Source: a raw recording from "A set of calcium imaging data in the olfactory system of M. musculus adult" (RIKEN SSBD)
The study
Two-photon GCaMP imaging in living adult mice of sensory neuron cell bodies, their axon terminals in glomeruli, and mitral/tufted cells. The collection compares activity during nasal airflow (natural breathing, artificial sniffing or continuous flow) and during odors at several dilutions. Narrow strips were scanned at about 28 Hz to follow single sniff cycles.

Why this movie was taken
It is one odor trial of many, not chosen for what it shows. The mouse is tracheotomized; GCaMP3 (brighter when calcium rises) is in olfactory bulb mitral/tufted cells, inferred to be dendrites in glomeruli. Acetophenone 1:100 (inferred from the label) is given for 12 s, onset inferred at about 55 s, so offset near 67 s. Artificial sniffing is inferred at one cycle per 0.6 s. Both panels show the same 429 x 24 µm strip, 0.66 µm per pixel. Top: fluorescence, fixed contrast. Bottom: dF/F against the mean of 48-53 s, blurred 4 µm: black no change, red +30%, yellow +80%, white +150% or more, blue -25%, cyan -50%. Frames are 0.106 s apart, each the mean of 3 scans, covering 48.0-75.8 s of 81 s. No motion or bleaching correction; detector offset not subtracted.

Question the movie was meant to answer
Does mitral/tufted cell calcium change around the odor exposure, and if so where, when and in which direction, and does it vary with the sniff cycle?

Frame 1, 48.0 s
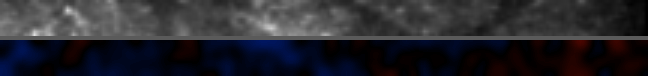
Mitral and tufted cells are the output neurons of the olfactory bulb. Each normally sends one apical dendrite into a single glomerulus, where its tuft receives glutamate from sensory axons that all express the same odorant receptor. Periglomerular and short-axon cells shape that input, and granule cells inhibit the lateral dendrites deeper down. Spikes and synaptic drive let calcium into the tuft, and GCaMP3 reports it, though with a decay of several hundred milliseconds that would blunt a 0.6 s sniff rhythm. Because the mouse is tracheotomized, nasal airflow is set by the experimenter, so the trial can separate airflow-driven activity from the response to acetophenone, which may excite some glomeruli and suppress others.

The cells are now in their pre-odor state, about 7 s before the inferred onset, probably with air already cycling through the nose. Resting GCaMP3 shows mottled neuropil with a few brighter knots and short processes, consistent with intermingled dendrites, in two or three brighter territories that could be separate glomeruli. Calcium sits close to baseline: much of the brighter neuropil is slightly below its mean, perhaps a trough between sniffs, while small rises at the dim end are probably mostly photon noise. One frame cannot show a rhythm.

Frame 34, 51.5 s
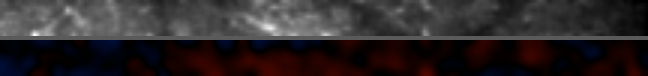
The mitral and tufted cells are already following a rhythm before odor, at about the inferred 0.6 s sniff period. GCaMP3 in the middle territory peaks near 48.3, 49.0, 49.5, 50.2, 50.8 and 51.4 s and dips between, swinging roughly 6% either side of its mean. The dimmer neuropil beside it does the same, the outermost bright-end neuropil peaks about 0.1 s earlier, and the inner bright-end group barely takes part. Airflow alone is probably driving some sensory axons and bursts in their target tufts; tufted and some mitral cells lock to sniffing without odor in other mice [PMC7378796]. The rise from 48 s to 51.5 s therefore compares a trough with a point just past a peak, and no sustained change underlies it.

The dim end has no clear cycle, apart from a brief spread-out rise of about 5% near 49.2 s that is soon lost. Tissue pulsation with each sniff is the main alternative, but sideways movement at this rhythm is only about 0.1 µm or less and the territories differ in timing, so movement alone explains it poorly. These swings set the size an acetophenone response must exceed.

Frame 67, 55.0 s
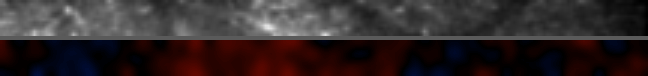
The mitral and tufted cells reach the inferred odor onset without an odor response, still pulsing with the airflow rhythm. GCaMP3 in the middle territory peaks near 52.0, 52.5, 53.2, 53.7, 54.3 and 55.0 s, with the dimmer neuropil beside it in step and the outermost bright-end neuropil about 0.1 s ahead. Peaks reach roughly 3-9% above baseline and each is followed by a dip of about 4-7%. The raised signal at 55.0 s is thus one crest of a regular cycle, and the mean level stays flat across the interval. The inner bright-end group and the dim end change little.

The cycle began well before 55 s, so acetophenone did not cause it. Airflow probably excites sensory axons mechanically, or carries traces of ambient odor, and synchronized tufts in a few territories follow each inhalation. Local movement may add a little, but the stable timing difference between territories favors neural drive. An odor response here must now stand above both the crests and the troughs of this rhythm.

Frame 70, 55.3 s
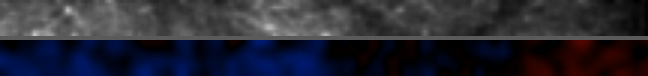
The mitral and tufted dendrites pass through an ordinary trough of the airflow rhythm within about 0.3 s of the inferred odor onset. The outermost bright-end neuropil leads, dipping by 55.1 s; the middle territory and the dimmer neuropil beside it follow, from about 5% above baseline at 55.0-55.1 s to 4-6% below at 55.3 s. Trough depth, timing and order match the cycles before it, the previous trough having come near 54.7 s. The dim end does not follow and sits about 3% above baseline, within its earlier fluctuations.

The fall therefore needs no odor-evoked inhibition, which would be unlikely so soon after onset, and no special focal shift. Between inhalations the airflow drive on sensory axons probably lapses and tuft calcium falls. Acetophenone has not yet visibly reached these glomeruli; the next upstroke, due at about 55.4 s, is the first at which inhaled odor could add to it.

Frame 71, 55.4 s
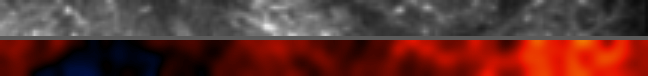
The mitral and tufted cells now show the first calcium rise large enough to be an odor response. GCaMP3 climbs within about 0.1 s, most strongly at the dim end, from roughly 3% to 30-45% above baseline. Dimmer neuropil toward the middle reaches about 10-20%, and the middle territory swings from about 6% below baseline to roughly 12% above it, already beyond its pre-odor crests. Part of the bright-end territory stays slightly below baseline, so the rise is uneven.

The rise starts on the upstroke already due in the airflow rhythm, about 0.4 s after inferred onset. The first inhalation carrying enough acetophenone has probably begun driving sensory axons, whose glutamate triggers synchronous bursts in the tufts of responsive glomeruli. The dim end followed airflow poorly before, so its lead points to odor rather than air. The slight rise there at 55.3 s was no larger than its earlier fluctuations.

Small bright processes stand out more sharply in the dim half, which fits calcium entering individual dendrites. Whether the rise persists or repeats with each sniff remains open.

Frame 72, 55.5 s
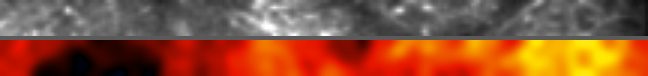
The mitral and tufted dendrites are now in a strong, graded calcium rise that continues the one begun at 55.4 s. Within about 0.1 s the dim end goes from 30-50% to roughly 60-80% above baseline, and the middle territory from 10-20% to about 25-45%, well beyond the pre-odor fluctuations. Part of the bright-end territory only returns to baseline, and a small patch between the middle and the dim half lags.

Acetophenone is probably driving sensory axons of several glomeruli together, with external tufted cells perhaps amplifying the bursts in their tufts. The weakly responding dendrites may belong to a glomerulus whose receptor binds the odor poorly, or be held down by inhibition.

The bright processes keep their positions while the surrounding neuropil brightens, so refocusing now looks too weak to explain most of the rise. The dim end's lead is partly its low resting fluorescence, because the middle territory also brightens clearly in absolute terms.

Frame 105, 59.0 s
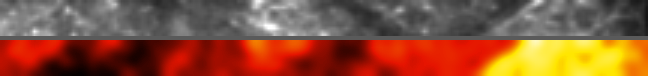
The mitral and tufted dendrites combine a sustained odor response with a strong sniff-paced rhythm from the first cycles. The dim end rises over the first inhalations, with successive GCaMP3 crests of about 94, 118 and 123% at 55.7, 56.2 and 56.8 s and still about 110% at 59.2 s, and never falls below 80%. The middle territory crests at about 61% at 56.1 and 56.8 s, then eases to 47% by 58.6 s and about 40% by 59.2 s, while its troughs sink from about 35-39% to 20%. Each inhalation probably delivers a new pulse of acetophenone to the sensory axons, and calcium does not clear fully before the next.

The dim-end domain has a sharp edge along an oblique process, so it is probably one glomerulus; the adjoining neuropil crests at only about 40-50%. At the bright end, the outermost neuropil swings between roughly 15 and 38% while the inner group slowly rises to about 15% and barely cycles. Both crests and troughs fall faster in the middle than at the dim end, so sniff phase does not explain the difference. Receptor adaptation, presynaptic inhibition of sensory axons or periglomerular inhibition could weaken drive to one glomerulus first; indicator saturation might partly hide decline in the other.

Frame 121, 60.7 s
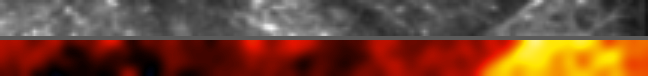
The mitral and tufted dendrites continue the sniff-paced calcium rhythm on top of their sustained odor response. GCaMP3 peaks near 59.2, 59.8 and 60.4 s and dips near 59.5, 60.1 and 60.7 s, at the same 0.6 s spacing as the airflow rhythm before odor. The middle territory swings between roughly 15 and 40% above baseline, twice its pre-odor swing, while the dim-end glomerulus swings between about 70 and 105-110% and never nears baseline. Each inhalation probably delivers a pulse of acetophenone that drives sensory axons and synchronous tuft bursts, with slow indicator decay and continuing drive filling the gaps.

Peaks change little across these three cycles, but those at the dim end are below the 123% reached at 56.8 s, so a slow decline runs beneath the rhythm; the low signal at 60.7 s itself is a trough. The dim end loses about a third of its signal in 0.3 s, compatible with a decay constant near half a second; the middle's deeper swing may need faster clearance or inhibition between inhalations. The outermost bright-end neuropil peaks slightly before the other territories, and the inner bright-end group stays within 10%, so uniform focal movement is a poor explanation.

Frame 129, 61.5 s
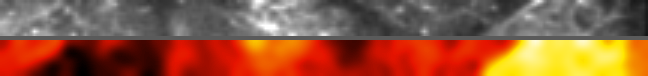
The mitral and tufted dendrites complete one more calcium cycle and climb into the next, following the sniff rhythm. From the 60.7 s trough, GCaMP3 rises to a peak near 61.0 s, falls by 61.3 s and peaks again around 61.5 s. The middle territory swings between roughly 12 and 40% above baseline, while the dim-end glomerulus moves between about 70 and 100%, riding on a far higher floor. Each inhalation probably still delivers effective acetophenone drive; the middle's peaks hold and those of the dim end slip only slightly from cycle to cycle.

The outermost bright-end neuropil joins this rhythm, rising from about 15% to 35%, yet the group beside it across an oblique border stays within about 10% of baseline and barely cycles. The bright end therefore probably contains two dendritic groups, perhaps from different glomeruli. The quiet group shows no sustained suppression.

Its steadiness, and the slightly earlier peaks of its outermost neighbor, argue against uniform focal movement. The rhythm more likely follows pulsed sensory input to selected glomeruli.

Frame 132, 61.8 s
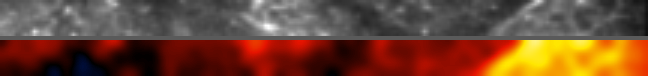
The mitral and tufted dendrites enter the falling phase of another sniff-paced cycle. GCaMP3 holds near its peak until 61.6 s, then drops by 61.8 s, about 0.6 s after the previous trough. The middle territory falls from about 40 to 16% above baseline and the outermost bright-end neuropil from about 31 to 11%, while the dim-end glomerulus falls from about 99 to 70%. Sensory drive probably lapses between inhalations, with continuing input and slow indicator decay keeping the strongest glomerulus high.

The quiet bright-end group slips too, from about 8 to 4%, and small patches in it lie slightly below baseline. Its swing is only a fraction of that in the responsive neuropil beside it. Shared scattered or out-of-focus light, a weak response of its own, or slight movement could produce that much. Lateral inhibition could also lower the quiet dendrites, but this dip is within pre-odor fluctuations. The fall keeps the size, timing and territory order of earlier cycles, so it reads as the trough between two inhalations, and the sustained difference between territories remains the firmest odor response.

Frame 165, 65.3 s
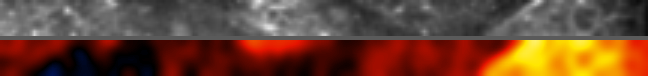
The mitral and tufted dendrites keep pulsing with each sniff while their odor response slowly declines. Six more GCaMP3 cycles pass between 61.8 and 65.3 s. Dim-end crests step down from about 97% at 62.2 s to 79% at 65.1 s and its troughs from about 67 to 57%. The middle territory's crests fall from about 37 to 27% and its troughs from about 16 to 6%. The highs and lows seen there near 64.6 and 63.7 s are a crest and a trough of this cycle. The dim-end glomerulus, still bounded by the oblique process, is therefore driven by every inhalation but adapting gradually. Receptor adaptation or growing inhibition of sensory axons could reduce the drive.

The tissue also shifts sideways by a few tenths of a micrometre during the odor, too little and too slow to make the rhythm, though slow refocusing could contribute to the decline.

Small patches in the quiet bright-end group lie slightly below baseline at the same sites, mainly in the troughs. Weak lateral inhibition is possible, but the slow displacement could do this. Within the strong glomerulus, a dark-centred ring responds less than its neuropil; it may be a cell body whose nucleus excludes GCaMP3, or a capillary.

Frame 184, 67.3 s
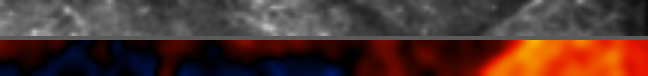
The mitral and tufted dendrites keep their sniff-paced calcium rhythm right up to the inferred odor offset, then start to fall below its usual floor. GCaMP3 is high at 65.7, 66.4 and 67.0 s and low at 66.1 and 66.7 s. The decline has levelled off: dim-end crests stay near 80% and troughs near 55% above baseline, and the middle territory swings between about 5 and 26-31%. Each inhalation was probably still delivering effective acetophenone drive through the one that peaked at 66.9-67.0 s.

By 67.3 s the dim-end glomerulus has dropped to about 46%, below its previous troughs, and the middle to about 2%, with the quiet bright-end group slightly below baseline. The middle's fall of about 26 percentage points in 0.4 s is similar to those after earlier crests, so it needs no focal movement. Falling through the usual floor, so close to the inferred offset, suggests that odor withdrawal has begun to act. The next inhalation should show whether odor drive has ended.

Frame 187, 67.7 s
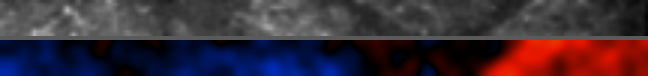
The mitral and tufted dendrites miss their next sniff-paced calcium rise, so acetophenone drive has probably ended, close to the inferred offset. After peaks at 65.7, 66.4 and 67.0 s, another was due near 67.6 s, but GCaMP3 keeps falling through 67.7 s. The dim-end glomerulus declines steadily from about 46% to 20% above baseline and its neighbouring neuropil falls almost to baseline. Without fresh pulses from sensory axons, tuft calcium is probably being cleared, and this fall fits a decay constant of roughly half a second. A stop in artificial sniffing could also remove the peak.

The middle territory sinks to about 8% below baseline and the outermost bright-end neuropil similarly, while the quiet group goes only about 3% below. The middle is already as low as a pre-odor trough, and no airflow-paced upstroke follows, so sniff phase alone is a poor explanation. Inhibition recruited by the odor, or loss of the airflow-driven activity present before it, could lower calcium. Bleaching is too slow, since the pre-odor level held flat. Slow focal drift remains possible, although the bright processes largely keep their positions.

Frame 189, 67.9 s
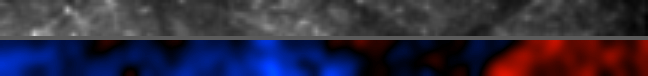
The mitral and tufted dendrites keep losing calcium with no new sniff-paced rise, now about 0.9 s after the last peak. In the dim-end glomerulus, GCaMP3 falls from about 20-35% to 10-25% above baseline, a decline that still fits indicator decay once acetophenone drive stops. Its inner neuropil fades faster than the strip along the oblique border, perhaps because tufts clear calcium at different rates, though the difference is small. The neighbouring neuropil now hovers at baseline. The next peak would be due near 68.2 s, so one skipped rise still cannot separate odor offset from halted airflow.

The middle territory sinks further below its pre-odor level, mostly to 10-20%, with one patch reaching about 25%. Inhibition outlasting the odor, or loss of airflow-driven input, could lower calcium in its tufts. That deepest patch, however, lies where a bright process fades while another nearby stands out more, so local displacement may exaggerate the undershoot there.

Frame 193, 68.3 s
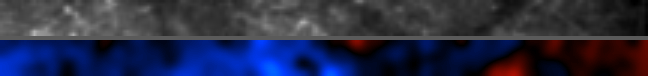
The mitral and tufted dendrites miss a second sniff-paced rise, the one due near 68.2 s, and even the small airflow rhythm present before odor is not visible. In the dim-end glomerulus, GCaMP3 drifts down from about 12% to 3% above baseline. This slow slide, without swings, fits calcium clearance and indicator decay after acetophenone input ends. Only the strip by the oblique border stays near 10-15%, extending the uneven recovery seen at 67.9 s. If clean-air sniffing continues, tufts that answered it before odor now hardly do, as after adaptation of the sensory neurons or inhibition left by the odor; halted airflow would look the same at this moment.

The middle territory stops sinking and holds about 18% below its pre-odor level, the outermost bright-end neuropil about 16% below, while the quiet group and the neuropil beside the middle are only a few percent under baseline. The two deepest deficits are in territories that pulsed clearly with airflow before odor, so loss of that input is a good candidate, as is lasting inhibition. However, an arched process now stands out within the middle where others fade, so a small focal offset probably contributes.

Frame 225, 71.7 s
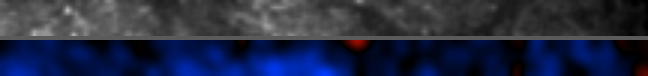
The mitral and tufted dendrites finish recovering from the odor response, and an airflow rhythm returns. At the dim end, GCaMP3 reaches baseline in most neuropil by about 68.5 s and in the strip by the oblique border by about 69 s, after which the glomerulus lies about 5-8% below its pre-odor level. Clearance is thus complete about 2 s after the inferred offset.

The middle territory is lowest, about 18-23% below baseline, from 68.4 to 71.0 s. Within this deficit, swings that were almost absent at 68-69 s reappear near 69.3 and 69.9 s, then grow, with crests at 70.5, 71.1 and 71.8 s reaching about 10% below baseline. They return at the 0.6 s spacing and phase of the earlier sniffing, and the outermost bright-end neuropil again peaks first. Artificial sniffing therefore probably continued throughout, while the odor left these tufts briefly unresponsive to air, through sensory adaptation or inhibition.

From 70.5 to 71.1 s an arched process also fades as an oblique one beside it sharpens, while the slow tissue shift that built up during odor starts to reverse. Refocusing may shape the local pattern, but does not explain a rhythm that disappears and returns in phase.

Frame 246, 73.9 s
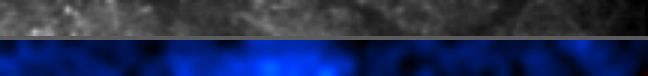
The mitral and tufted dendrites show no returning odor response: the dim-end glomerulus stays mostly 5-10% below its pre-odor level, so the acetophenone excitation is finished. The middle territory remains depressed but keeps pulsing. Its GCaMP3 signal is low at 72.1, 72.7, 73.2 and 73.9 s, about 18-24% below baseline, and recovers at 72.4, 72.9 and 73.6 s to roughly 7-13% below.

This 0.6 s cycle, in phase with the sniffing before and during odor, means artificial sniffing is probably continuing in clean air, so halted airflow is an unlikely cause of the undershoot. The swing is about three-quarters of its pre-odor size, as if airflow drive to these tufts has largely recovered. The arched and oblique processes stand out when the signal is high at 72.4 s and fade when it is low at 73.9 s. Dendrites filled with GCaMP3 would do this as calcium rises, and sideways movement at the sniff rhythm is about 0.1 µm or less, so movement is at most a modest part of the cycle. The depression beneath it could be lasting inhibition, incompletely restored airflow drive or a slow focal shift.

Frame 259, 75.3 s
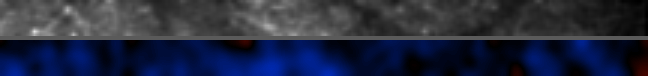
The mitral and tufted dendrites stay free of any odor response about 8 s after the inferred offset, while the middle territory continues its airflow rhythm. GCaMP3 there is lowest at 73.9, 74.5 and 75.1 s and high near 74.1, 74.8 and 75.3 s, close to the 0.6 s sniff cycle. This strengthens the case that artificial sniffing continues in clean air. The dim-end glomerulus, the strongest responder to acetophenone, shows no comparable rhythm, so its earlier large excess depended on odor rather than airflow alone.

The outermost bright-end neuropil cycles too, again reaching its highs slightly before the middle. That lag was present before and during odor, which favors airflow-driven tufts over tissue moving as one piece. The arched process brightens with the highs, as calcium in that dendrite would make it do, and small local refocusing may add to it. Troughs after 73.9 s reach about 16-20% below baseline and the highs about 10%, so the rhythm rides on a persistent deficit. Lingering inhibition, weaker airflow drive or slow focal drift could maintain it.

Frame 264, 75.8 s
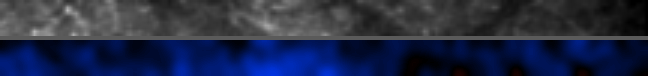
The mitral and tufted dendrites pass through one more airflow-paced cycle with no odor response. In the middle territory, GCaMP3 falls from about 9% below baseline at 75.3 s to about 19% below at 75.7 s, slightly deeper in its lower part, then begins to recover at 75.8 s. This trough comes about 0.6 s after the one at 75.1 s, as continued clean-air sniffing predicts.

The neuropil between the middle and the dim-end glomerulus briefly edges to baseline or just above at 75.4-75.5 s, while the dim-end glomerulus stays about 5-8% below without a clear cycle. Airflow thus probably drives tufts in the middle territory while leaving the strongest odor responder largely silent, so the two stimuli engage different sets of glomeruli. Small changes in the bright processes as the signal falls leave room for a minor movement component.

The trial shows sniff-paced, glomerulus-specific excitation during acetophenone, laid over an airflow rhythm that was nearly lost for about 2 s after odor and then returned. The later deficit has partly eased, which bleaching would not do. Inhibition, reduced airflow drive or a slow focal shift could each leave it.

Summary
Mitral and tufted cells carry olfactory bulb output. Sensory axons excite their apical tufts within glomeruli, while local interneurons shape that drive. GCaMP3 reports the resulting calcium with a lag. Before odor, the middle territory and outermost bright-end neuropil already pulsed about 5-6% either side of baseline every 0.6 s, probably driven by airflow. From 55.4 s, on the next upstroke, acetophenone added a steep rise. The dim-end glomerulus crested near 120% and the middle territory near 60% by 56.8 s, while one bright-end group reached only about 15%. Peaks recurred with every sniff until 67.0 s on a slowly declining elevation. The peaks due near 67.6 and 68.2 s failed, and the dim-end glomerulus reached baseline by 68.5-69 s, consistent with a decay constant of about 0.5 s. The middle territory fell about 20% below its pre-odor level and its airflow rhythm nearly vanished for about 2 s, then returned in phase on a partly recovering deficit.

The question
Largely answered. Calcium clearly rose around the inferred odor exposure, from 55.4 s, strongest in the dim-end glomerulus, weaker in the middle and outermost bright-end neuropil, and least in one bright-end group. It varied with the inferred sniff cycle throughout: a small rhythm before odor in some territories, about twice as large there during odor, newly strong in the dim-end glomerulus, almost absent at 68-69 s, and back at about three-quarters of its earlier size from 70 s. The outermost bright-end neuropil led the middle by about 0.06 s in each main epoch, and sideways movement at the sniff rhythm was about 0.1 µm or less, so movement is unlikely to make the rhythm. After 67.0 s signal fell below baseline, most in the middle and outermost bright-end neuropil. Three repeat trials of the same field show the same sequence. No sniff trace was recorded, so absolute sniff phase is unknown.

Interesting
1. Airflow and odor engage different glomeruli. The middle territory pulses with air alone, while the dim-end glomerulus, the strongest odor responder, shows at most a trace of that rhythm. Mechanosensitivity or ambient odor may drive the first group. The contrast is fairly certain, its cause is not. Stopping and restarting clean airflow, and imaging sensory axon terminals, would test this.

2. The response fades faster in some territories. Between 56-58 s and 64.5-67 s the dim-end glomerulus keeps about 64% of its cycle-averaged response and the middle about 39%; two repeats give about 67% against 43-45%. Presynaptic inhibition or receptor adaptation may differ between glomeruli. Confidence is moderate, because saturation and a slow tissue shift could mislead. Axon-terminal imaging across dilutions, with and without GABA-B block, would locate the difference.

3. The undershoot is deepest where the airflow rhythm was strongest before odor (spatial correlation about 0.9 in all four trials), not where odor excited most. Odor may leave inhibition or sensory adaptation that removes airflow-driven activity. Confidence is moderate: the rhythm itself is lost and returns, and bleaching would not recover, but a tissue shift of up to about 1 µm builds up during odor and partly reverses afterward. A calcium-insensitive second fluorophore and clean-air trials with a halt in sniffing would test this.

